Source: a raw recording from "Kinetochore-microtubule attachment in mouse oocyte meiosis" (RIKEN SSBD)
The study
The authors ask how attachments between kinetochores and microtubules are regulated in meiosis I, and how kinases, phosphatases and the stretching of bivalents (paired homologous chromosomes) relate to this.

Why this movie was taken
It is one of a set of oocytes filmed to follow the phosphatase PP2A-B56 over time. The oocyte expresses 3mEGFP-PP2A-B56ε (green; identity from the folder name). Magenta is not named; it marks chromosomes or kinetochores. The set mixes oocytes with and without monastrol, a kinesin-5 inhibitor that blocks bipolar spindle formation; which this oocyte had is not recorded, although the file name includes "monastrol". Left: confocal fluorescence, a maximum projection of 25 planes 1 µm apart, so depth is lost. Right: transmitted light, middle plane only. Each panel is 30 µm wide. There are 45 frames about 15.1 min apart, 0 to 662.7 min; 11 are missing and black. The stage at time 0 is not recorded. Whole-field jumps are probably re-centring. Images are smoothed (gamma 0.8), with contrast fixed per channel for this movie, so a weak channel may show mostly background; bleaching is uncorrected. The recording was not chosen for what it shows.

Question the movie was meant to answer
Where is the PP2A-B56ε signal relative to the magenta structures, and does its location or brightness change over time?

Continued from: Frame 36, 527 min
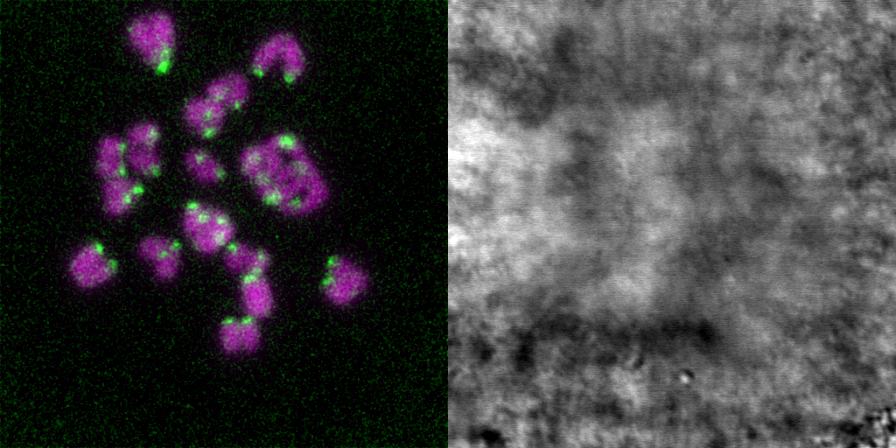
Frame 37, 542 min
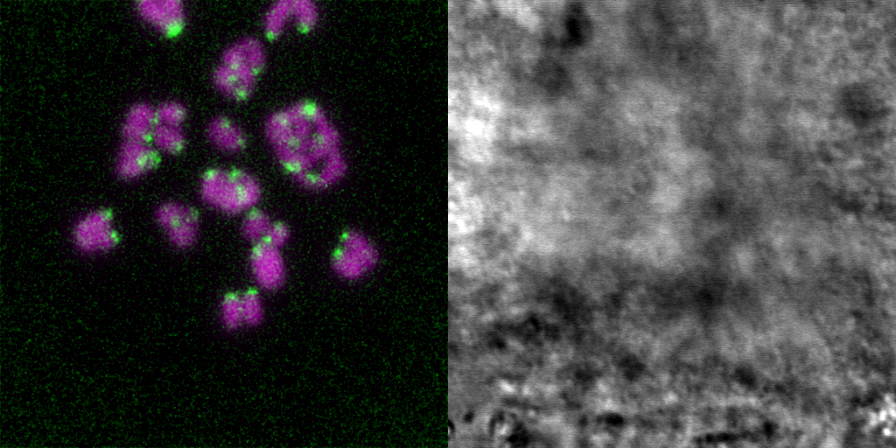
The oocyte's bivalents go on turning and jostling within the rosette just over eight hours after nuclear breakdown, still without a plate, while PP2A-B56ε stays on their probable kinetochores. Inner groups tighten: the two upper bivalents overlap more, and in the flank trio the two-lobed bivalent slides about 1 µm against its partner, keeping a spot on the inward side of each lobe. The inner bivalent on the ring bivalent's flank slides farther across it, carrying its own pair of spots. The isolated outer bivalents shift by only about 1 µm or less relative to their neighbours. These uneven moves suggest local microtubule forces, not a collective step to bipolarity.

The large central bivalent turns again, and the two spots paired at one end separate from about 1 to 1.6 µm. This makes the sister-kinetochore reading at 527 min less likely and two overlapping bivalents more plausible, though rotation could change the spacing.

The ring bivalent's spots stay about 4 µm apart and its neighbour's about 2.5 µm, so stretching does not progress. PP2A-B56ε brightness shows no common change, and monastrol-like monopolarity still fits best.

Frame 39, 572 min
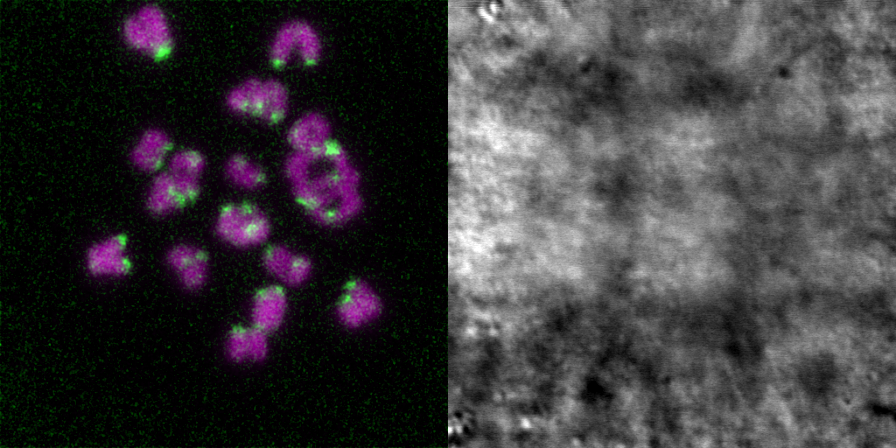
The oocyte's bivalents exchange neighbours within the rosette nearly nine hours after nuclear breakdown, without forming a plate or separating homologues, while PP2A-B56ε stays on their probable kinetochores. A rounded body emerges outward from the ring bivalent's upper end. It is most likely the inner bivalent that lay across the ring at 542 min: by 557 min its place there is empty and a body with a similar pair of weaker spots overlaps the upper end. Those spots remain separate from the ring's bright upper spot, which therefore belongs to the ring bivalent itself. The spots across the ring remain about 4 µm apart. The passing bivalent could have distorted the ring's outline, so neither its shape nor a steady spacing proves tension.

Elsewhere, the two upper bivalents overlap almost completely, then spread side by side with their spots along the inward edge. In the flank trio, the two-lobed bivalent leaves one partner and overlaps the other. Such reshuffling with inward-facing kinetochores suits bivalents moving around a common pole.

PP2A-B56ε spots hold to 557 min and are slightly dimmer at 572 min together with the cytoplasm, so this gives no clear evidence of release; monastrol-like monopolarity with sustained retention still fits.

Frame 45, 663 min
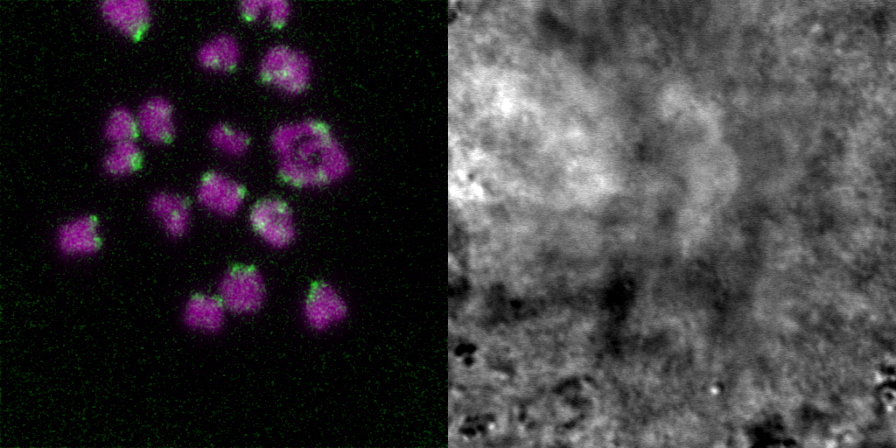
The oocyte remains in meiosis I about ten hours after nuclear breakdown: its bivalents still exchange neighbours, but they neither align nor separate homologues. Two sibling oocytes of the same set stretched their bivalents and separated homologues by 392 min of recording, so this one is clearly delayed or arrested. In other work, mouse oocytes lacking kinesin-5 show almost no spindle elongation or anaphase entry (PMC12457643). A spindle-checkpoint arrest on a monastrol-like monopolar spindle is therefore likely, although neither the drug nor the checkpoint is reported here.

The large central bivalent splits side by side by 587 min, and by 648 min one part has joined the lower neighbour, so it was two overlapping bivalents, not sister kinetochores resolving. Between 602 and 648 min the rounded body leaves the ring bivalent, probably coming to overlap an upper bivalent. The ring keeps its upper PP2A-B56ε signal and becomes rounder, with its spots still about 4 µm apart. The rounding argues against strong tension, but the held spacing does not exclude a weak pull.

PP2A-B56ε stays on the inward-facing, probable kinetochores, but by 648–663 min its spots are about one fifth dimmer than at 602 min. The cytoplasmic and chromosome signals also fall, so bleaching may account for this and a modest release cannot be excluded. In this oocyte the phosphatase accumulated gradually and then persisted without clear bipolar stretching, so such stretching seems unnecessary for its recruitment.

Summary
The oocyte resumes meiosis I, condenses its bivalents and arranges them around an unseen microtubule mass, while PP2A-B56ε moves from cytoplasm to probable kinetochores. PP2A-B56ε is largely excluded from the nucleus until 30 min and fills it by 45 min, so the envelope opens between these times; the nucleolus disperses by 60 min. Bivalents resolve by 90 min and form an open ring by 120–136 min. Weak PP2A-B56ε spots are present at inward-facing tips by 120 min, cover most bivalents by 196 min, strengthen until about 422 min, hold until about 557 min and are roughly a quarter dimmer by 663 min, when cytoplasm and chromosomes have also faded. In other work, BubR1 recruits this phosphatase, which opposes Aurora phosphorylation (PMC7072534).

The bivalents turn, exchange neighbours and gradually spread, mostly keeping both homologues' spots toward the centre. No plate, general stretching or homologue separation appears by about ten hours after nuclear breakdown, whereas two sibling oocytes separated homologues by 392 min of recording. This probably reflects monastrol-induced monopolarity and checkpoint arrest, but neither treatment nor microtubules are shown, and slow or failed spindle assembly remains possible.

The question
The movie answers this largely. PP2A-B56ε is weaker over the nucleus at first, then concentrates at discrete sites on the bivalents, usually their inward-facing ends. The brighter spots gain about threefold over their surroundings from 196 to 422 min while cytoplasmic signal falls by about half, so recruitment is real and outweighs bleaching. The later plateau and decline are less certain, because bleaching, depth, rotation and some display saturation affect them. Kinetochore identity is inferred from position. Recruitment occurs without clear bipolar stretching, so stretching seems unnecessary here, in line with other work reporting tension-independent accumulation in oocytes (PMC7072534). In one sibling whose bivalents stretched, the spots lost about 40% from 181 to 361 min while cytoplasm and chromosomes kept their brightness. Stretching therefore does not simply add PP2A-B56ε, although sibling treatments are not recorded and a labelled comparison is needed.

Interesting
First, the bivalents disperse: their array widens from about 17 µm at 196 min to about 20 by 24 µm at 572 min. Chromokinesin push or growing microtubules could drive this. Dispersal is fairly certain, its cause is not; image microtubules in 3D and deplete the chromokinesin Kid.

Second, homologues in C-shaped and horseshoe bivalents splay while both kinetochores face inward; one pair separates from about 1.1 to 2.1 µm between 392 and 467 min. A ring bivalent's opposed spots also part, from about 2.9 µm at 422 min to 4 µm at 512 min, and stay there. Chiasmata may act as hinges during attachment to one pole, or a few bivalents may feel local tension. Confidence is moderate because rotation could mimic both; 3D kinetochore tracking and cold-stable microtubule staining would test it.

Third, at 45 min PP2A-B56ε fills the former nuclear space more brightly than the cytoplasm, while the nucleolus persists and still excludes it. The envelope thus leaks before nuclear contents fully reorganize, and the excess may only reflect fewer organelles there. The entry is fairly certain, the reason for the excess is not; rapid single-plane imaging with a lamina marker and inert dextran would test it.

